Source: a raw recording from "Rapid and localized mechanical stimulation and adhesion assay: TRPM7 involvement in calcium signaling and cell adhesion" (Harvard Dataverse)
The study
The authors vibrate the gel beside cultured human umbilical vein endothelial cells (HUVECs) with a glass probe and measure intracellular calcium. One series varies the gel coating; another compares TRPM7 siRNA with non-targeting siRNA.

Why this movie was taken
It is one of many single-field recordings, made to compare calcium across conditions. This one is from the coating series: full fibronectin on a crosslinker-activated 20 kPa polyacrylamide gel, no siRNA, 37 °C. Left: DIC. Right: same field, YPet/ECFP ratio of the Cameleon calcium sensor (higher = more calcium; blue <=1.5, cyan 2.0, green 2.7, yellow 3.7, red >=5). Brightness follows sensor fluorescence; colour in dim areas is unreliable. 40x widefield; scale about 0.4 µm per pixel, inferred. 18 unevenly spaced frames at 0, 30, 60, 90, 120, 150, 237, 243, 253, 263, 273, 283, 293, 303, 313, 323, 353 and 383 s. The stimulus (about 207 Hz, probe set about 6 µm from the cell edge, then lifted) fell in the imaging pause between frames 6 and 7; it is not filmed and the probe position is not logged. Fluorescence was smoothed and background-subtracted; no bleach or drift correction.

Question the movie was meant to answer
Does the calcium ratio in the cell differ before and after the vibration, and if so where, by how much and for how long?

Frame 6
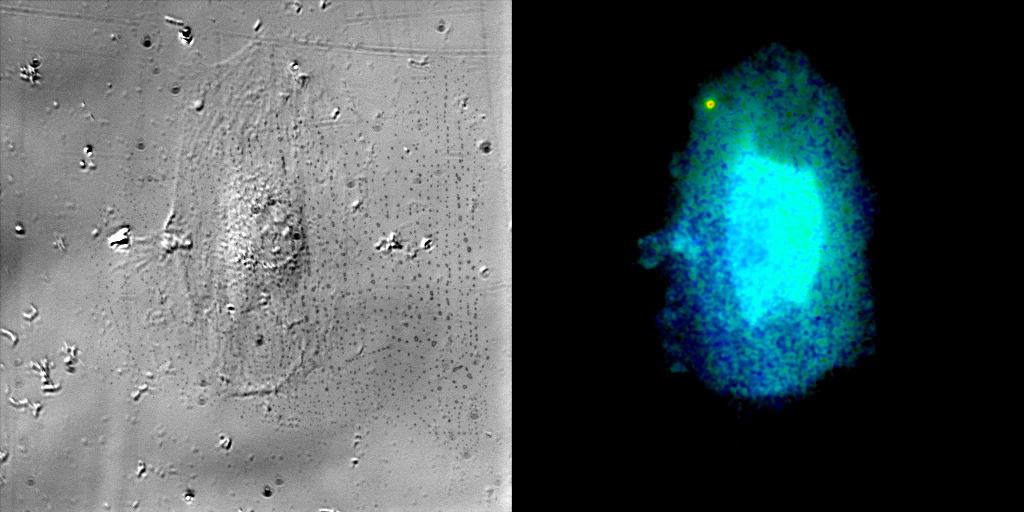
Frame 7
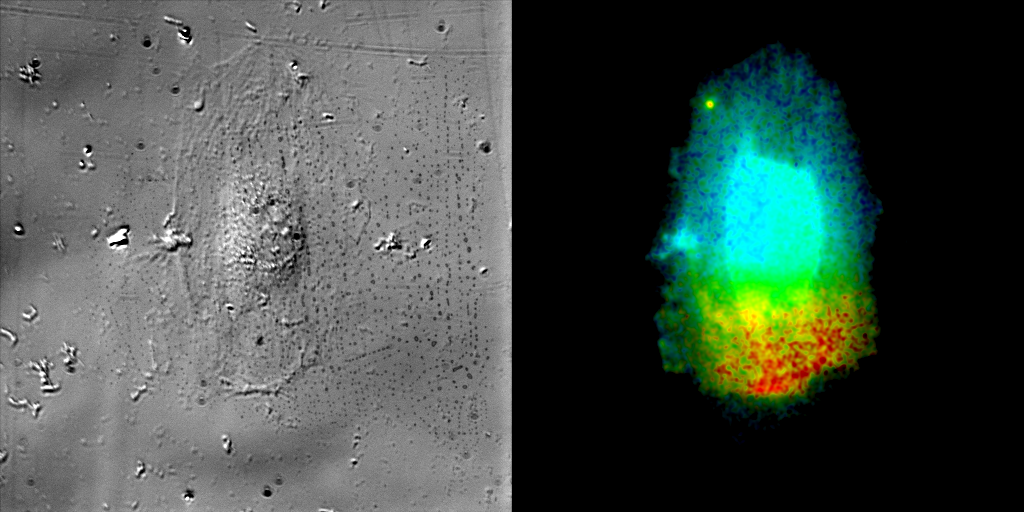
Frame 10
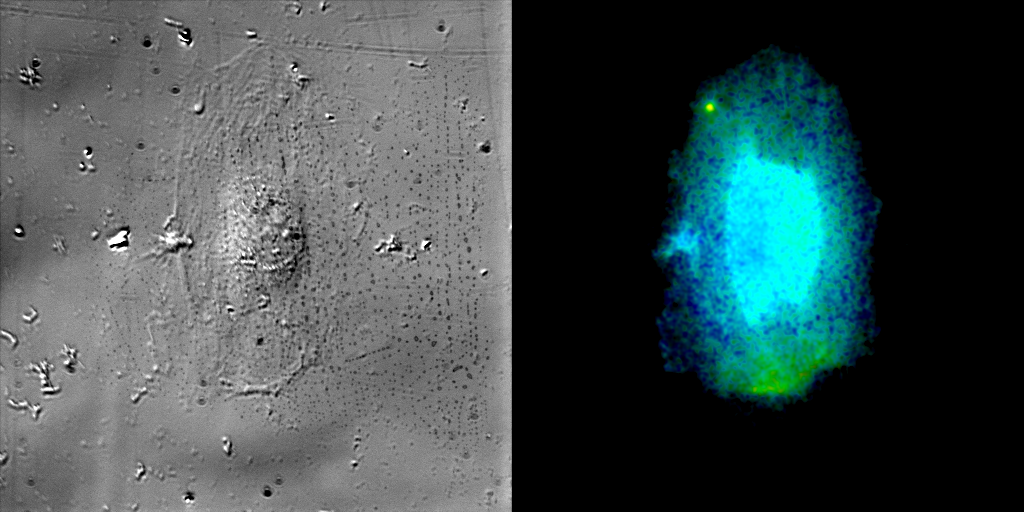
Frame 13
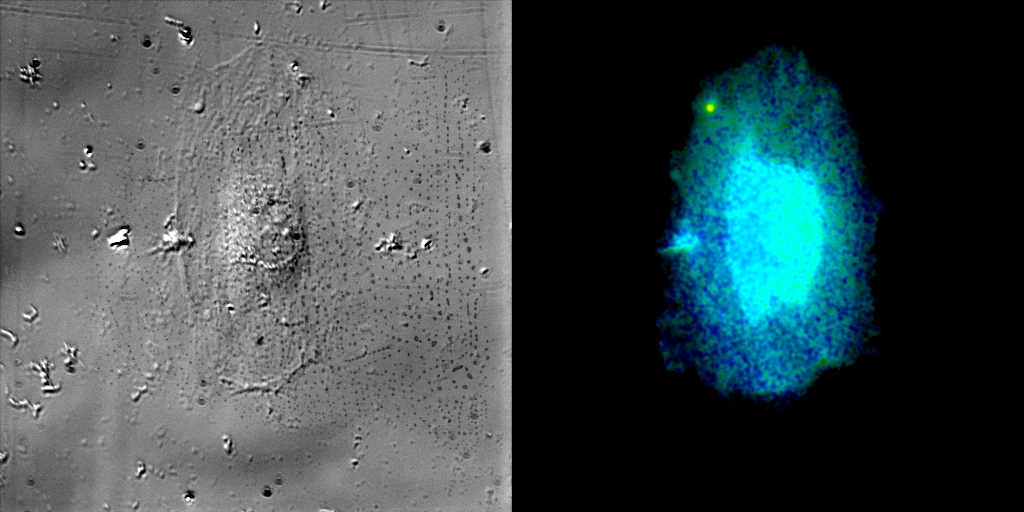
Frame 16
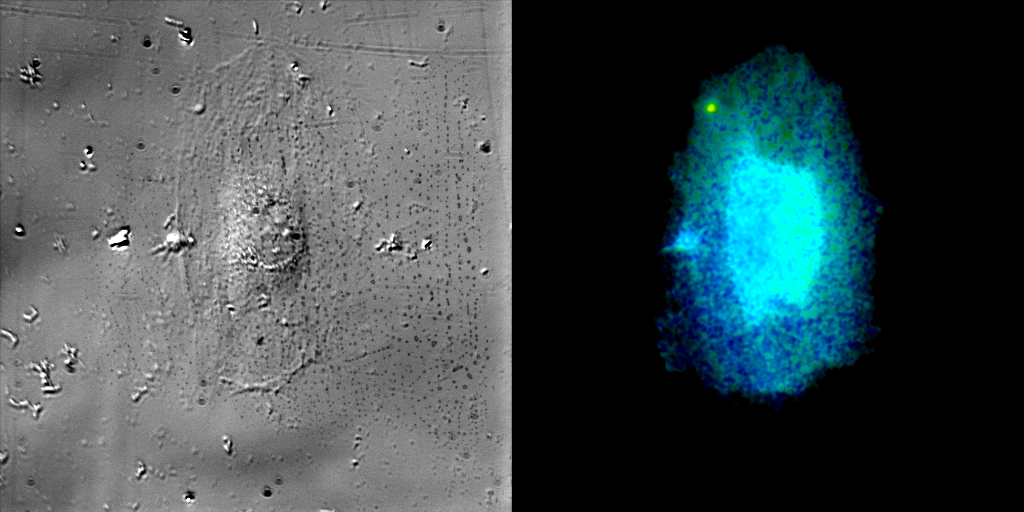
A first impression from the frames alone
The residual calcium patch shifts sideways along the margin and rebounds on one flank. Seen: the residual rise is broad along the margin in frame 9, strongest near the middle of the margin in frame 10, fainter in frame 11, centred on the nuclear-side flank in frame 12, and reduced to a speck on that flank in frame 13. The earlier notes called frame 12 a rebound in place; the sequence can also be read as activity moving along the edge. Inference: candidates are a slow wave of channel opening or IP3-receptor release along the rim, two independent edge sites, or a mobile ruffle carrying the source. Passive clearance would not raise one site while its neighbour falls. The lamella is dim and the frames are 10 s apart.

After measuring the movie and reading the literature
A second calcium pulse beside the shaken edge
In one blood-vessel cell, one side of the vibrated edge brightened again for a single image about 45 seconds after filming resumed, while the neighbouring edge kept fading, which suggests a second local calcium pulse of unknown cause.

What cannot be tested comes first. The separate YPet and ECFP images, the probe position, faster frames and drug treatments are unavailable, so source and trigger are open. The finding is one rebound in one cell.

This HUVEC answered a probe vibration with a calcium rise confined to its lower pole. As it faded, the first reader saw the last patch shift along the margin and flare again on one flank.

The flare is there. In fixed discs the middle of the margin falls steadily from 1.77 times baseline in frame 9 to 1.43, 1.21, 1.09 and 1.00. The right flank goes 1.70, 1.31, 1.20, then 1.32 in frame 12, and 1.01 ten seconds later. Flank minus rest of the pole is 0.084 ln units, against at most 0.016 either way in ten comparison pairs. It covers adjacent perimeter bins and survives one-pixel misregistration.

Some measurements point the other way. Discs elsewhere in the cell change as much in baseline, a blob-area test was uninformative, central flank brightness falls slightly, and a half-pixel image shift coincides with the rise. DIC differences also rise modestly then, more in the middle than on the flank. The images are smoothed, background-subtracted per frame, colour-coded and clipped at ratios 1.5 and 5. A frame-wide background error would not pick out one flank, but loss of ECFP signal there is not excluded.

The slide is not established. The peak stays put in frames 9 and 10, is a plateau in frame 11 and sits on the flank in frame 12, while the centroid moves slightly the other way before jumping. Two sites with separate timing is the simpler reading, but the early flank bump is weak, and 10 s sampling could hide a fast wave. The frame 13 speck is noise-level.

Passive clearance fails, since it cannot raise the flank while its neighbour falls. A fresh local calcium source is inferred.

Late local rises appear in 2 of 5 other movies: one clear, one weaker and after a 30 s gap, both full-fibronectin. A third full-fibronectin cell decays smoothly; the low-fibronectin cell shows only isolated tiles and the uncoated cell none. No coating effect is claimed.

The paper takes one maximum per region and noticed no flickers at its frame rate. The nearest paper opened, the group's 2011 study, separates global from local responses and implicates stretch-activated entry and stores. Peripheral flickers and front-edge pulses are known. What is left as new is one late, local re-rise at a vibrated margin.

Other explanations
1. Slow wave along the rim (about 14%). For: peak moves x=258 to 296 between frames 10 and 12. Against: peak still in frames 9-10, plateau in frame 11, centroid moves slightly the other way before jumping. About 16 um in 10 s is not excluded.

2. Measurement artefact: ECFP loss, background offset, focus or drift (about 10%). For: central flank brightness falls 0.859 to 0.824; 0.55 px shift coincides; whole-cell nulls reach +0.12. Against: outer and inner flank brightness rises slightly (1.035 to 1.045, 1.009 to 1.017) while the middle falls 1.030 to 0.964; the rise survives +/-1 px; ten local null pairs show nothing similar. Channel data would decide it and are not available.

3. Mobile ruffle (about 5%). For: a fold lies on this margin; DIC differences rise modestly at 11-13. Against: the middle, which does not rebound, changes more; no new ruffle seen.

4. Passive clearance at different rates (about 3%). For: fits frames 9-11. Against: cannot raise the flank while its neighbour falls.

5. Spontaneous edge pulse (about 18%, counted within the best explanation). For: such pulses are known. Against: none found at the flank in six baseline frames, which are 30 s apart and could miss one.

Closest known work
Nearest opened: PMC3203865 (keyword passages). Same group, HUVECs, Cameleon and gel vibration; responses global in most cells, mainly local with stores or PLC blocked, dependent on external calcium and stretch-activated channels. No late local rebound in the passages read; that rebound is what is left as new.

PMC6685976 (keyword passages): Piezo1 calcium flickers driven by MLCK and traction, more often at the periphery. Same: local peripheral events. Differs: no external vibration.

PMC4421034 (review, keyword passages): local calcium pulses at the front of migrating cells, attributed to IP3 receptors, RTK signalling and TRP channels. Same kind of event; differs in context.

PMC3505761 (Wei 2009, calcium flickers): tried, not in the open collection. PMC4422584 cites flickers as 10 ms to 4 s. Our event's duration is bounded only by the 10 s sampling, so it could be as short; its patch is about 20 um wide.

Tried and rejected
- Whole-field DIC registration: shifts up to 3.5 px disagreed with pole-only DIC. Dropped; key discs redone unregistered with a +/-1 px stress test. The perimeter map of a check used the dropped registration; its result agrees with the unregistered profile.
- Blob area above 0.05: nulls 258-4008 px against 1132 px, uninformative.
- Whole-cell maximum disc change: nulls reach 0.12, not decisive. Replaced, after seeing this, by flank minus rest of pole; the flank was chosen from the first reader's note, so the null is not blind.
- Steady glide along the edge: centroid does not support it.
- Frame 13 speck: noise-level.
- Coating dependence: withdrawn, too few cells.
- Searches for caveolar edge initiation, leader-cell pulses and post-stretch repeats found no closer case.
- Not possible here: raw YPet and ECFP, probe position, faster imaging, inhibitors.

